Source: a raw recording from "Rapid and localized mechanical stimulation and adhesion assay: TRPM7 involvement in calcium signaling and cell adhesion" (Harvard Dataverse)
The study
The authors vibrate the gel beside single human umbilical vein endothelial cells (HUVECs) with a glass probe and record calcium, varying either the gel coating or TRPM7 channel expression (siRNA).

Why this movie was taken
It is one of many single-field recordings, in the series comparing gel coatings. This 20 kPa polyacrylamide gel had 5% of the normal fibronectin and no crosslinker; no siRNA; 37 °C. Left: DIC. Right: same field, YPet/ECFP ratio of the Cameleon calcium sensor (higher = more calcium), log colours: blue ≤1.5, cyan 2.0, green 2.7, yellow 3.7, red ≥5. Brightness follows sensor fluorescence; colour in dim areas is unreliable, and YPet saturation lowers the ratio in the brightest pixels. 40x widefield; about 0.4 µm per pixel (inferred). 25 uneven frames: 0-120 s every 30 s, a gap, then 270-356 s at 6-10 s intervals, then every 30 s to 656 s. The stimulus (about 207 Hz, brief, probe nominally 6 µm from the cell edge) fell in the unfilmed gap, frames 5-6 (120-270 s); probe position is not logged. Channels smoothed, background-subtracted and aligned; no bleach or drift correction.

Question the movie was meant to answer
Does the calcium ratio change after vibration on this gel, and if so where, by how much and for how long?

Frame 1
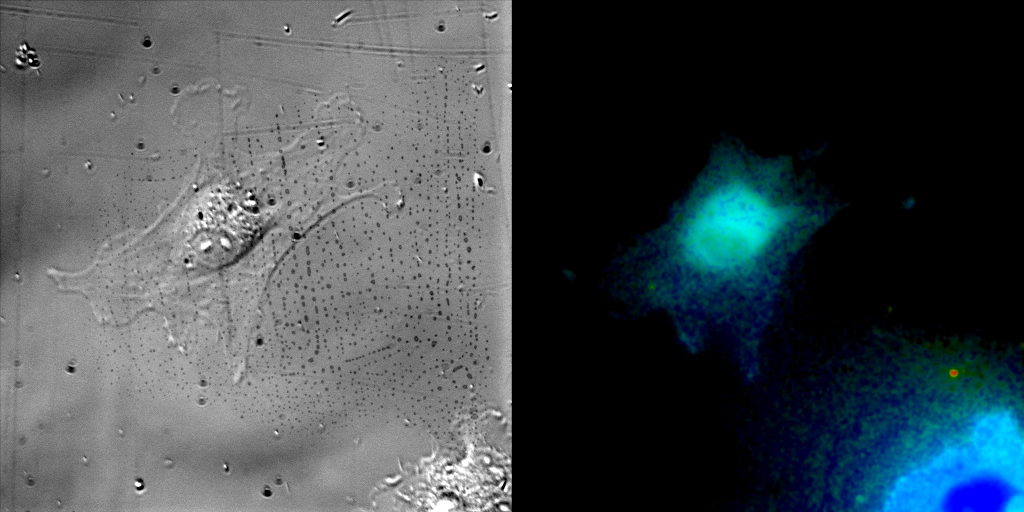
The subject is a single endothelial cell, of the type that lines blood vessels and normally senses flow and stretch. Its integrins grip fibronectin and couple the substrate to the actin cytoskeleton. In endothelial cells generally, pumps keep resting cytosolic calcium near 100 nM, and force can raise it through stretch-sensitive channels such as TRPM7 or by release from the ER. Cameleon reports this because calcium-bound calmodulin folds onto its partner peptide, increasing energy transfer from ECFP to YPet. Vibrating a gel with sparse, uncrosslinked fibronectin asks whether so weak an attachment can still pass on enough force to trigger a calcium signal.

Before stimulation, the central cell looks alive and at rest. It has spread into a thin, many-pointed lamella around a thick body with a nucleus, visible nucleoli and granular organelles, so it has found enough adhesion to spread. Its body holds a fairly even ratio of about 2, slightly higher over the nuclear region, with no local hotspot or wave; one frame cannot exclude slow oscillation. The thin lamella contains too little sensor to read reliably. The much brighter neighbour in the corner probably reads low because YPet is saturated, not because its calcium is low. The small high-ratio spot near it is probably a fluorescent particle or vesicle.

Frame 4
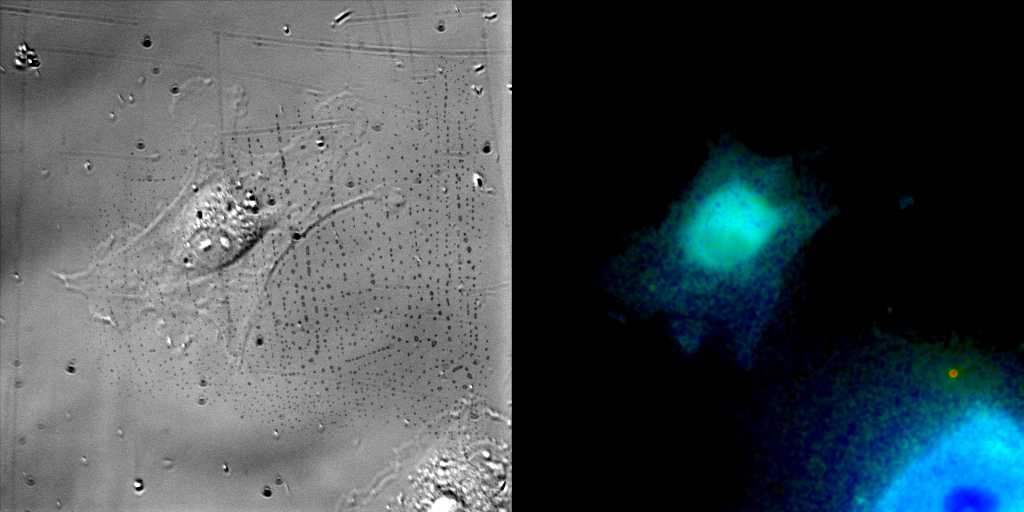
The central cell keeps its calcium at rest while continuing to remodel its edges. Its body stays near a ratio of 2 in all four samples, without a wave or hotspot, so pumps are probably balancing leak. This makes a usable pre-vibration baseline, though a transient shorter than the roughly 27 s sampling could be missed.

Several lamellar tips, notably the lower tail and the far pointed end, pull in slightly, and the upper edges lose relief. Actomyosin tension is probably outpulling sparse integrin-fibronectin attachments, although a small focus change could also soften the edges.

The neighbour is more active: its margin pushes outward and its lobed body becomes a smoother, broader slope. Flattening or migration would thin the sensor-filled body, consistent with the shrinking low-ratio core and with the saturation reading, so this is not evidence of a calcium change. The high-ratio spot stays fixed as the cell moves, favouring a stuck particle over a vesicle.

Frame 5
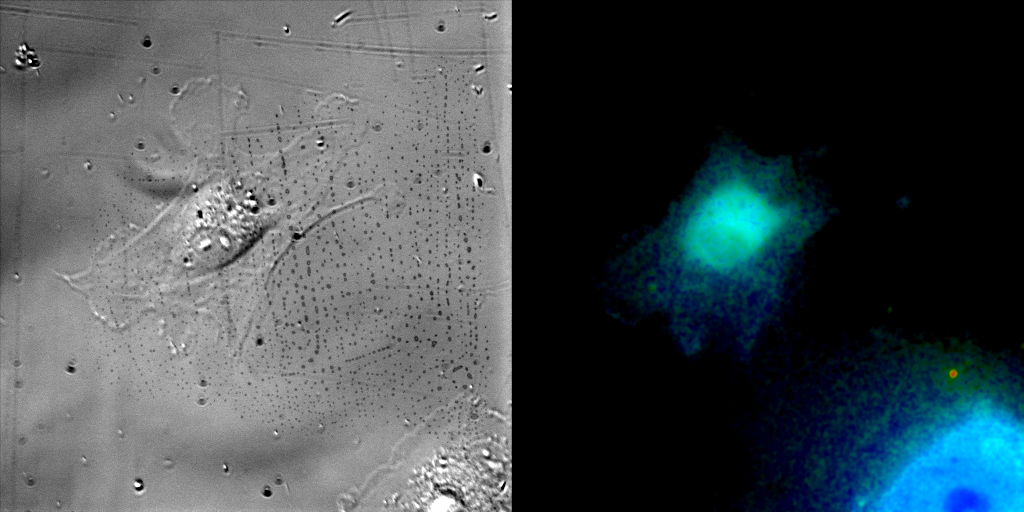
The central cell keeps its calcium at rest as the stimulus approaches. Its body stays smooth at about 2.05 and its left lamella near 1.8, no more different from the previous sample than earlier samples are from one another. In the neighbour only the saturated core reads slightly higher, continuing the slow change that has accompanied its flattening from the start, so neither cell gives a sign of calcium entry.

A curved, soft-edged shadow appears beside the upper-left lamella within this single interval, too abruptly and smoothly for a new protrusion. It is probably the out-of-focus probe tip being positioned. The calcium signal is no higher on that side of the body, so there is no sign yet that the cell senses the probe; the thin edge remains hard to read.

Meanwhile the lamella keeps remodelling: small ruffles dot the edge nearest the shadow, and the lower-left rim becomes a beaded, scalloped margin, probably from local actin assembly competing with contraction. The upper lamellar outline is clear again while gel marks stay equally sharp, so its earlier fading was probably reversible ruffling, not lasting detachment.

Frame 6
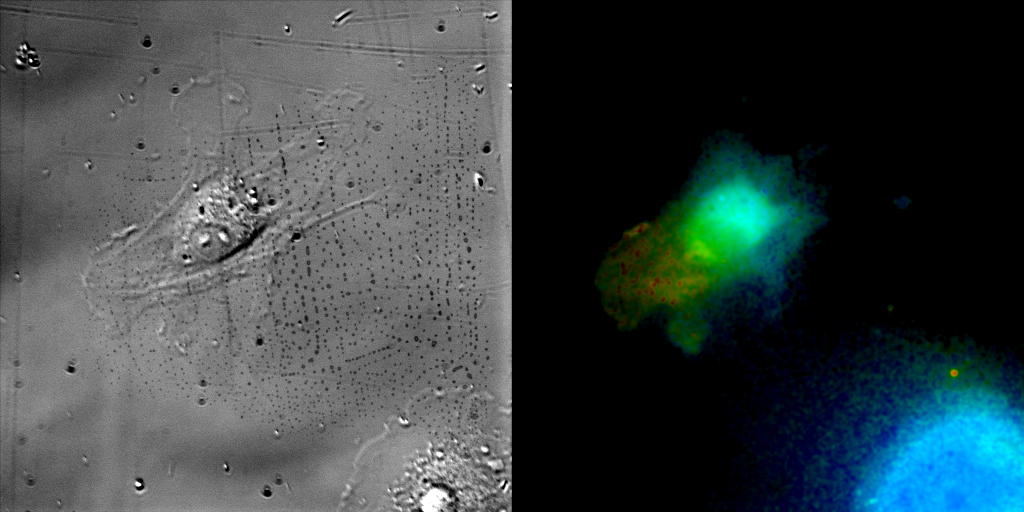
The central cell now holds a strong, local calcium rise. By the acquisition times this is the first frame after the gap, near 270 s, so about 150 s and the vibration separate it from the last. The left lamella averages about 3.4, up from 1.8, with patches to 5; the neighbouring lower lobe is up from 1.7 to 2.5. The signal falls through about 2.65 beside the nucleus to 2.1 on the far side of the body, barely above its start. The opposite lamella stays near 2, and the gradient continues into the well-labelled body, so this is not dim-area noise or drift.

So steep a gradient suggests recent or continuing local entry, perhaps through stretch-activated channels. In HUVECs on gels vibrated in a similar way, chelating external calcium abolished most responses, whereas depleting the ER left mainly local ones (PMC3203865). ER release, membrane damage or spontaneous activity remain possible here, and onset is unseen. The body edge nearest the earlier probe shadow reads only about 2.2, so the probe may have been moved before vibrating, or the left lamella responded most.

That lamella has lost its pointed tip, drawing in by roughly 10 µm to a rounded edge; the lower tail is gone too, and a sharp ruffle stands on the upper-left margin. Calcium-driven contraction is possible, but the tail was already shortening, and detachment could have come first. The neighbour shows no rise, though saturation could hide one. The probable probe shadow is gone.

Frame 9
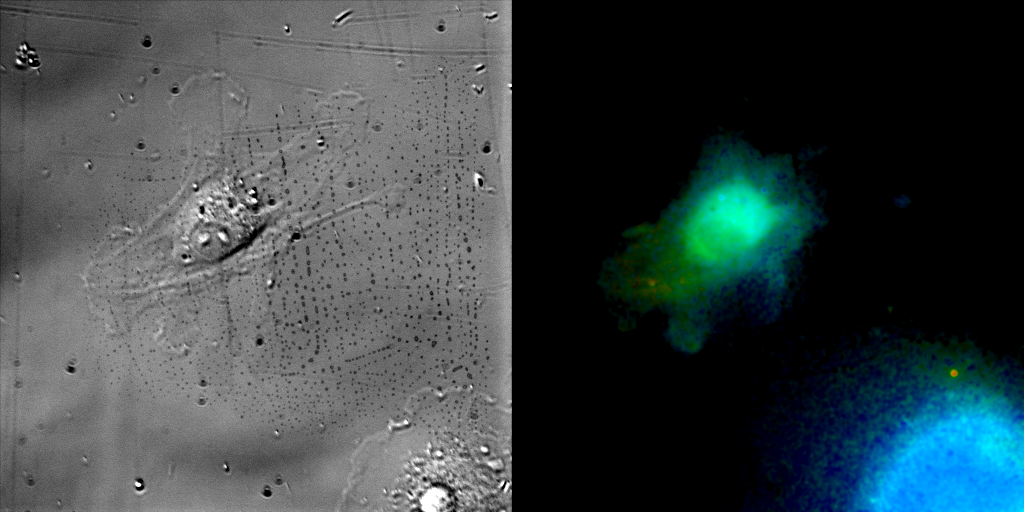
The central cell first lets calcium spread inward, then clears it. In the first 6 s after filming resumes, the left lamella falls slightly while the body rises: its middle goes from about 2.2 to 2.3, the upper body gains a similar few percent, and the lower lobe climbs to about 2.65. These small opposite changes, with no rise in the neighbour, fit calcium diffusing from the lamella or being passed on by brief ER release. The next 20 s bring a fall almost everywhere. By about 296 s the lamella averages 2.7, having lost some 45% of its rise, and the zone beside the nucleus is near 2.4.

Spreading alone would not lower lamella and body together, so ER and plasma-membrane pumps are probably removing calcium faster than any remaining source supplies it. That favours a finite transient over the sustained strong entry suggested earlier and makes a large open membrane tear unlikely; a resealed one remains possible. The surviving gradient could reflect residual entry or slow buffered diffusion. A small point of still higher ratio inside the lamella was already present before the stimulus, so it is probably a granule or vesicle, not the calcium source.

The lamella stays rounded with a wrinkled margin and does not regrow its tip, so lost adhesion or contraction outlasts the fast part of the signal. The ruffle on its upper margin subsides, roughly in step with the calcium. The neighbour shows no clear change.

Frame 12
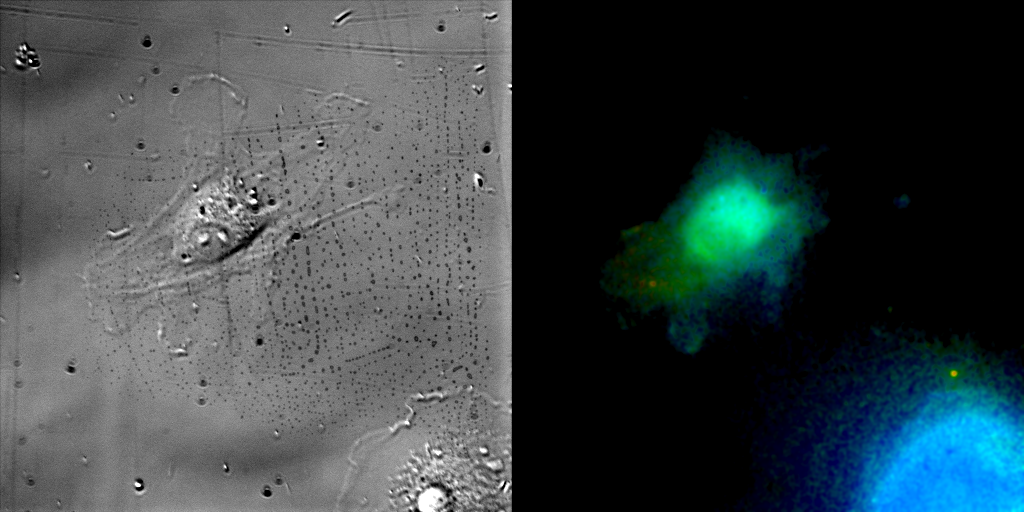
The central cell's recovery stalls. Over about 30 s of real time, ending near 326 s, the left lamella holds near 2.7, about half of its rise, and the zone beside the nucleus stays near 2.4, while most of the body is level or a few hundredths higher. Only the small lower lobe keeps falling, from about 2.2 to 2.0. A standing difference between lamella and body, after a faster fall, suggests that weak residual entry or slow release from stores and buffers briefly balances the pumps; it is not a second strong rise. Bleaching cannot make a plateau of this kind without also lowering the rest of the cell. The point of higher ratio in the lamella stays fixed and rides on its surroundings, as expected of a granule or vesicle.

Both cells meanwhile ruffle. The central cell's upper-left margin and lower lobe gain the clearest ridges, and the neighbour's edge folds into a thick, wavy rim, while gel marks keep the same focus. Actin is probably lifting poorly anchored membrane. Ruffling here returns without a new calcium rise, and the neighbour shows no readable one, so it need not be calcium-driven; a delayed mechanical response or ordinary motility could explain it.

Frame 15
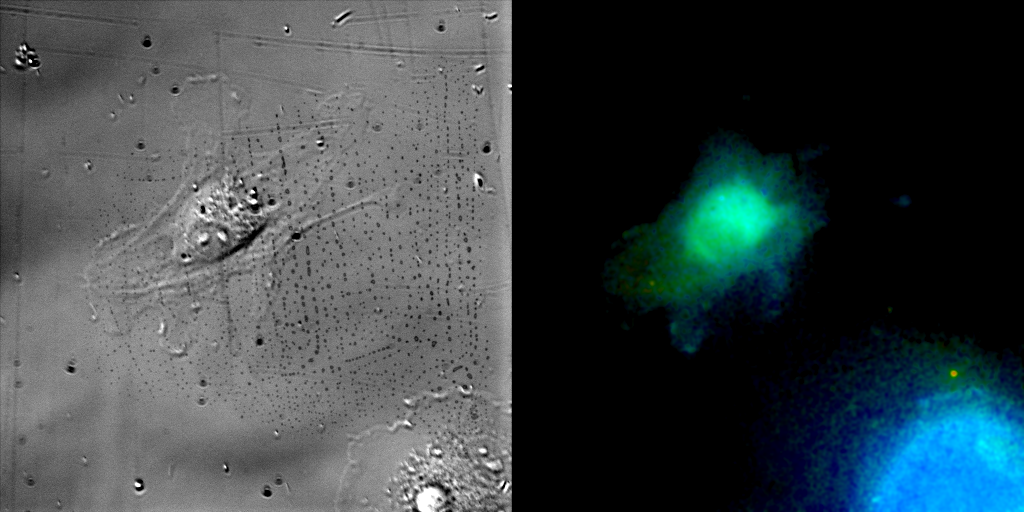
The central cell resumes clearing calcium from its left lamella, while its body changes little. Over roughly 30 s of real time, ending near 356 s, the lamella falls from about 2.7 to 2.4, and the zone beside the nucleus eases from about 2.4 to 2.3. Because the fall continues while the opposite lamella and the far body stay near their former values, the preceding plateau was probably real residual calcium, not an unreliable dim ratio, and bleaching common to the cell does not explain the loss. Pumps therefore outpace whatever held the plateau. A faint higher-ratio crescent beside the nucleus persists, so the body is not yet fully uniform. No second rise appears at least 86 s after the unfilmed stimulus.

The central cell's upper-left ruffle collapses over the same half minute, from a sharp ridge to a faint margin, and the upper lobes lose a little relief, while the lower lobe stays ruffled. Gel marks keep the same sharpness, so the membrane has probably folded back; a focus change would not spare one lobe. In the neighbour, the thick rim breaks into several smaller folds without an overall loss of relief. Its bright body keeps an unchanged ratio, so this rearrangement is again best read as actin-driven ruffling without a calcium signal.

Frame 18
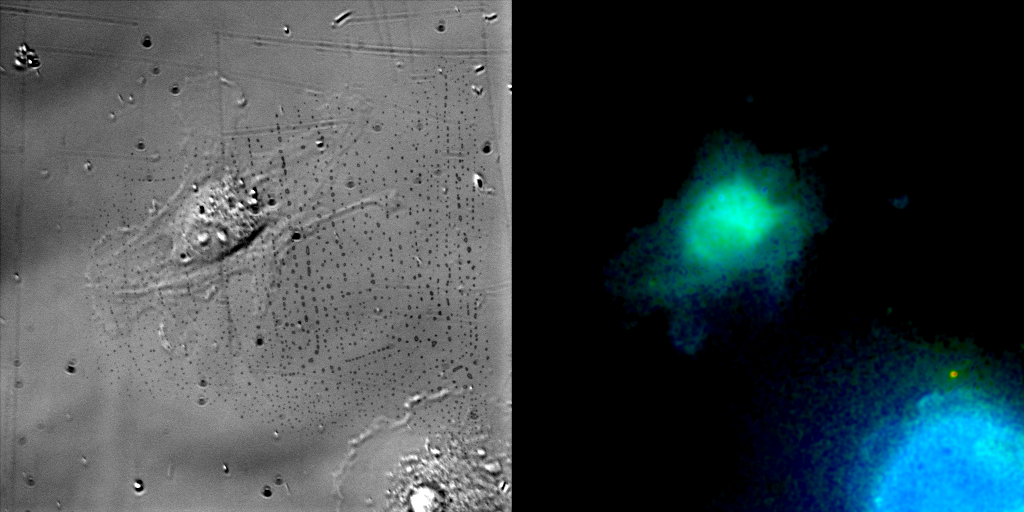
The central cell brings calcium in its left lamella back close to rest. Over about 90 s of real time, ending near 446 s, the lamella falls gradually from about 2.4 to just under 2, matching the opposite side, with less than a tenth of its rise left. This slow tail after the faster early fall fits pumps working near rest against little remaining entry. The opposite lamella and far body hold steady meanwhile, so bleaching is unlikely to create the decline. The body stays near 2.2, slightly uneven beside the nucleus, with no second rise at least 176 s after the unfilmed stimulus. The small point fades with the lamella but remains above it, as a bright granule or vesicle would when seen through the thin, recovering cytoplasm.

The left lamella stays blunt, so the lost tip outlasts the calcium signal.

The neighbour's margin changes from beaded to a thick, continuous ridge, while the central cell's upper-lobe edges stay faint. Sensor fluorescence now marks part of that ridge, suggesting a real cytoplasm-filled fold, probably actin-driven. The neighbour still gives no clear calcium signal.

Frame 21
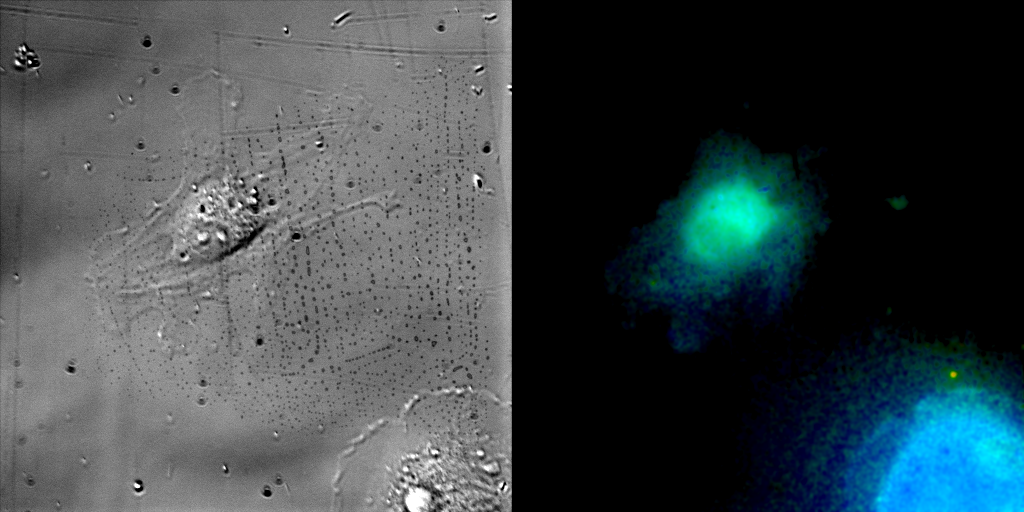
The central cell's body and left side finish recovering and show no second calcium rise up to about 536 s by the acquisition times, at least 266 s after the unfilmed stimulus. Its body holds near 2.2. By about 506 s the left lamella is down to roughly 1.85 and the lower lobe, which had risen with it, is near 1.7, both at their pre-stimulus values. They then stay there, which marks a real return to rest and not a continuing drift.

One small exception appears at the end of the interval. The sensor-filled swelling at the tip of the long process on the opposite side, near 1.8-1.9 until now, reads about 2.4 across most of its width in the 536 s frame alone. No other dim part of the cell changes with it. A brief local calcium event is possible, but a single frame of a dim spot cannot establish one.

The left lamella remains blunt, while ruffles keep shifting along its upper margin, so its actin is still active without visibly rebuilding the tip.

In the neighbour, the sensor-filled fold disappears early in the interval and the body edge becomes a smoother, broader front, probably as cytoplasm spreads into a flattening lamella. Its outer margin keeps reshaping, from thick ridge to finer scallops. These changes accompany no clear calcium signal, again suggesting motility that needs no large rise, though saturation limits that conclusion.

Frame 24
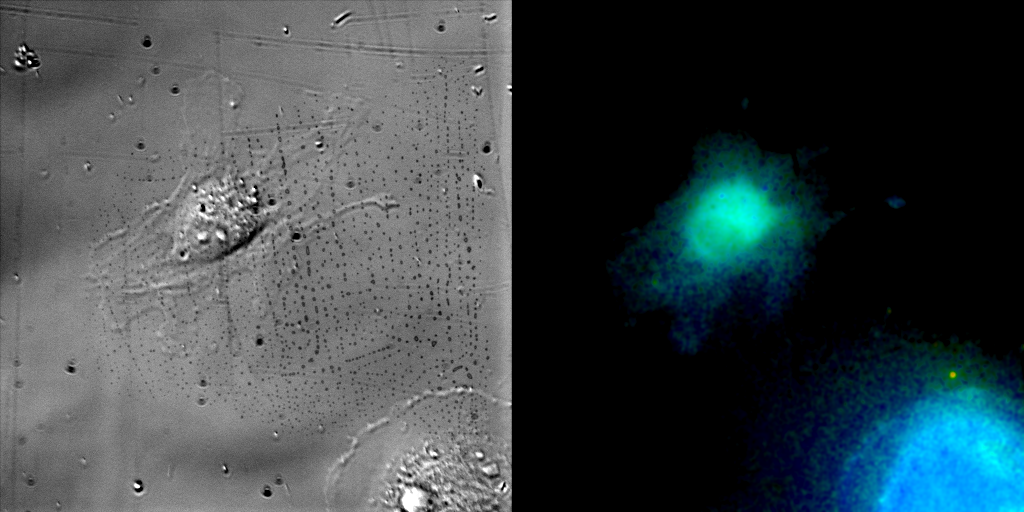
The central cell stays at rest, and its neighbour keeps flattening and spreading. By about 626 s on the acquisition clock, at least 356 s after the unfilmed stimulus, the central body still reads 2.1-2.2 and the left lamella stays near 1.85, its pre-stimulus value. No second rise appears in either, which supports one finite transient rather than repeated oscillation, though its onset and true peak are unknown.

The left lamella keeps reshaping its ruffled margin without rebuilding its tip. The sensor-filled swelling at the end of the opposite long process is back near 1.8 in the first 30 s and stays low, so its high reading was a flicker seen in one frame only, not a sustained level being cleared. Meanwhile the end of that process changes shape: its fan narrows and thickens into a blunt, two-pronged tip, as if the thin membrane were being drawn back.

The neighbour extends its left margin and smooths its scallops, while its bright body edge softens into a widening shoulder. Probably actin assembly pushes the lamella forward and cytoplasm spreads behind it. The ratio in its body does not change measurably during this spreading, so again no calcium entry can be read, within the limits set by saturation.

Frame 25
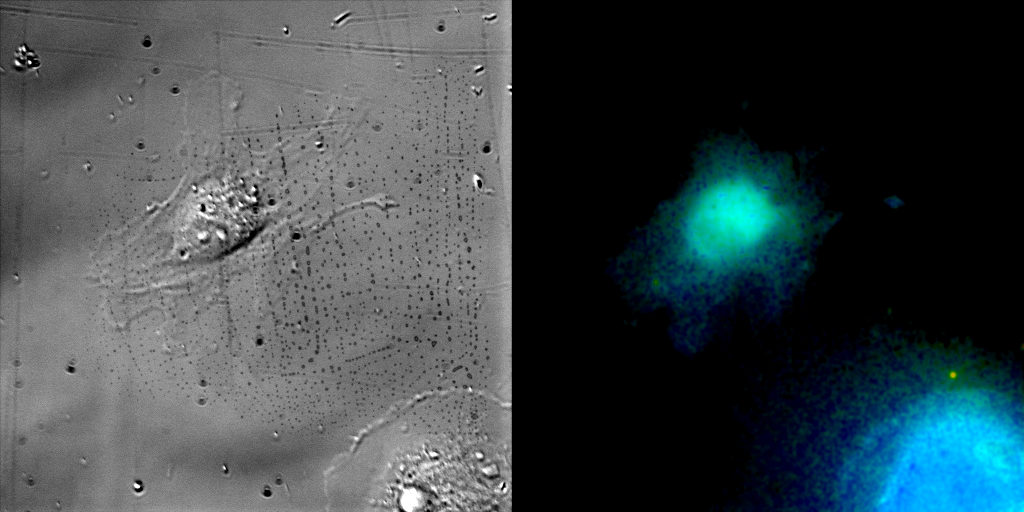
The central cell ends at rest, with no second calcium rise at least 386 s after the unfilmed stimulus. Over this last 30 s, its body stays near 2.1 and the left lamella near 1.85, both within a few hundredths of their first frames. The swelling on the long process also stays low.

Both cells keep moving their edges without a readable calcium change. A ruffle sharpens along the central cell's upper-left margin, probably as actin remodels, while the neighbour's left rim shifts and its sensor-filled shoulder barely moves in so short a time.

Over the whole movie, mean ratio in the left lamella was up from about 1.8 to 3.4 after the gap. It lost nearly half of that rise in the first 26 s filmed, paused until about 326 s, was within a tenth of baseline by about 446 s and reached it by about 506 s. A cell on sparse fibronectin can therefore give a local, reversible calcium signal; the unseen onset and lack of an unstimulated control leave vibration as its probable cause, unproven by this recording alone.

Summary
This endothelial cell grips the gel through integrins linked to actin, while pumps oppose calcium entry and ER release; Cameleon reports the balance. From 0 to 120 s on the acquisition clock, calcium stayed at rest (body about 2.05, left lamella about 1.8) while the edges remodelled. When filming resumed near 270 s, the left lamella averaged about 3.4 with patches to 5, grading through 2.65 beside the nucleus to just above 2.1 across the body. The opposite lamella stayed low, so the source was probably on the left side. In the first 6 s calcium also spread a little inward, raising mid-body by about 4% as the lamella fell. The lamella then dropped to about 2.7 by 296 s, paused there until about 326 s, and declined to just under 2 by 446 s and baseline by about 506 s. This fits pumps outrunning a finite source, with weak residual entry or release behind the pause. The body and left lamella showed no second rise by 656 s. The left tip, lost during the gap, never regrew, so its cause or consequence outlasted the signal. The neighbour kept flattening and extending its margin, without readable calcium change.

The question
Partly answered. The ratio is higher after the gap than in all five baseline frames (0-120 s). The rise is strongest in the left lamella, mean about 1.8 to 3.4; the lower lobe rises from 1.7 to about 2.6, and the zone beside the nucleus from 2.1 to about 2.7. Frame 6, near 270 s (labelled 137 s), shows it best. Nearly half is gone by 296 s and over nine tenths by 446 s; baseline is reached by about 506 s, at least 236 s and at most 386 s after the stimulus. True onset, peak and duration are unknown, and dim-lamella values are approximate. Bleaching is a poor explanation for the tail, because the opposite lamella and far body hold steady.

Vibration is the probable cause. Five other cells of this dataset, three on the same coating, one on full fibronectin and one on uncoated gel, were also steady before the gap and raised in the first frames after it. In earlier HUVEC work with a similar device, removing external calcium abolished most responses (PMC3203865). There is still no unstimulated control here, and probe position is unlogged. Because even the uncoated-gel cell responds, one cell cannot show the effect of this coating.

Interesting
1. Calcium spreads inward just after filming resumes: mid-body and upper body rise about 4% within 6 s while the lamella falls and the neighbour does not change. Confidence is moderate, since the step is small; another cell on this coating shows a larger inward advance over 10 s. Diffusion and ER release are both possible. Faster imaging with a cytosolic calcium buffer or blocked ER release would separate them.

2. After the gap, the lower tail has retracted as well as the left tip, and long ridges beneath the nucleus look more prominent. The changes are clear, but the tail was already shortening before the stimulus; tension-driven stress fibres or membrane folds are guesses. Actin and paxillin imaging, with myosin inhibition or calcium chelation, would separate contraction from detachment.

3. Recovery is slow and uneven, with a pause of about 30 s at half the rise, whereas four of the five other cells were mostly recovered within about 15-50 s of filming. Residual entry through weakly resealed or still-stretched membrane is a guess. External calcium chelation during the pause would test it.

4. The swelling at the end of the opposite process reads high in one frame, near 536 s, and is normal 30 s either side. A brief local calcium event is possible, but it is one dim sample. Faster late imaging would help.

5. The neighbour begins flattening before the gap and keeps spreading without readable calcium change. It may be a recently settled or post-mitotic cell spreading independently of the stimulus. Spreading is clear, its cause is not, and saturation limits the calcium reading. Longer prior filming, lower exposure and sham vibration would help.

